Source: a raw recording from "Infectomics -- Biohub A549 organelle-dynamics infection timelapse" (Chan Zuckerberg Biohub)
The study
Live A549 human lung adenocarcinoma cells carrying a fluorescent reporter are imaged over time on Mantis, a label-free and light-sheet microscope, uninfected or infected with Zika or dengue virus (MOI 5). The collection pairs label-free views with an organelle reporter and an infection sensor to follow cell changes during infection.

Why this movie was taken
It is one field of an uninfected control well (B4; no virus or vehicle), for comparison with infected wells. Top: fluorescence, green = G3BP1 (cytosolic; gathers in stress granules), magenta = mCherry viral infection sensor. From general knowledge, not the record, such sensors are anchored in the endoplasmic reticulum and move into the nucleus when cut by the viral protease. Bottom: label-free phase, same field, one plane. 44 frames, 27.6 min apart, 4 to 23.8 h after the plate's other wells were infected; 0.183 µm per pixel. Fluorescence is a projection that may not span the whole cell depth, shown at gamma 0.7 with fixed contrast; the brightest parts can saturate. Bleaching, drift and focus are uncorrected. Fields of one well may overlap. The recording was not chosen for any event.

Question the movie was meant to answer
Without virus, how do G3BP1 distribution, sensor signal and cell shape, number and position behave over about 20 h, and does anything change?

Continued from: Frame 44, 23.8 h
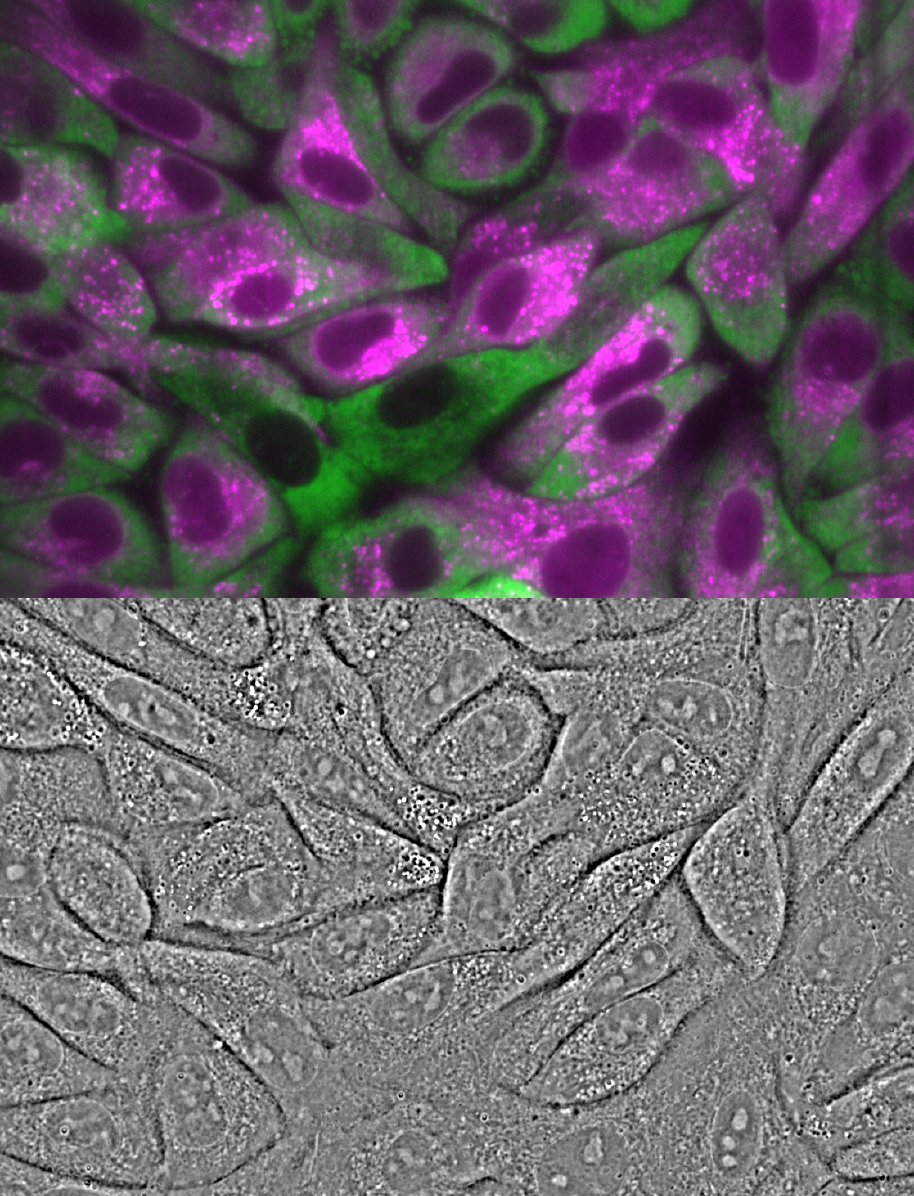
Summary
These A549 cells, an uninfected lung tumour line, spent the recording growing, crawling and dividing without visible stress. G3BP1, which condenses with stalled mRNA during stress, stayed diffuse in the cytosol and largely outside interphase nuclei. The mCherry sensor stayed mainly in perinuclear puncta, perhaps lysosomal or ER-associated deposits, with weak nuclear signal from 4.0 h.

Eleven cells divided in good view, from the granular cell (5.4–6.3 h) to the broad left cell (21.5–22.4 h), and about five more probably did so at the edges. They typically lost the nuclear outline, rounded and became two daughters within one to three frames, then rebuilt nuclei and flattened over about 0.5–1.5 h; a few nuclei stayed indented for many hours. During mitosis, G3BP1 entered the former nuclear space while puncta stayed outside the central zone (11.8, 18.7, 21.0 h); both patterns reversed as nuclei re-formed.

Between divisions, cells extended protrusions, released tails (9.5–10.0 h) and slid past neighbours. Daughters filled much of the open substrate: the share of the field with fluorescent cell signal rose from about 70% to over 90%. No death was evident.

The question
The movie answers this well for one field. G3BP1 redistributed only around mitosis, and compact granules did not become more frequent. The sensor's puncta moved with the cells and were passed to daughters; brief nuclear overlap resolved (8.6, 10.0–10.4, 15.5–16.4 h). After background subtraction, nuclear sensor stayed near 0.7 of the level around the nucleus throughout (medians 0.65–0.74, approximate segmentation). The field brightened late, but the sensor channel's empty background stepped down at 10.9 h and up at 19.7 h, at nearly the same times in other fields, so raw brightness should not be read as rising expression.

A dengue-infected field of the same experiment shows that both reporters can respond: its nuclear ratio rose from about 0.8 to 2.8, and its compact G3BP1 spots increased roughly tenfold. A published reporter of this kind likewise showed no nuclear increase in mock-infected cells (PMC9640912). Shape and position changed continually here, so rounding alone cannot indicate infection. Granules lasting under 27.6 min or outside the projection could be missed.

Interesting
1. The weak nuclear sensor signal follows each cell's sensor level (correlation about 0.6–0.7 between nucleus and surrounding cytoplasm), and the G3BP1-rich, sensor-poor cell and its daughters have the darkest nuclei (14.1, 23.8 h). In the dengue field this coupling is lost. Expression, leakage or out-of-focus light thus probably sets the background, so infection calls should use per-cell ratios. Fairly sure. Test: measure nuclear against cytoplasmic sensor in confocal stacks, with an uncleavable sensor as control.

2. Puncta occupy nuclear clefts, both in the daughter nucleus that smoothed by 23.8 h and in the one still notched over eleven hours after division; another nucleus, from the 10.4 h division, also stayed concave. Centrosome-gathered membranes could help indent nuclei, or simply settle there. The association is visible; the cause is a guess. Test: image centrosomes, lamin and lysosomes, with brief microtubule depolymerisation.

3. The G3BP1-rich cell's nucleus held its orientation until about 14.6 h, turned slowly from 15 h and swung fastest at 16.4–18.3 h, just before division at 18.7–19.2 h. In other human cells, dynein is recruited to the nuclear envelope specifically in G2 and helps position nucleus and centrosomes (PMC2850381), which could fit; so could unrelated migration. Low confidence, from one cell. Test: image DNA and centrosomes every minute, with dynein inhibition, across many cells.

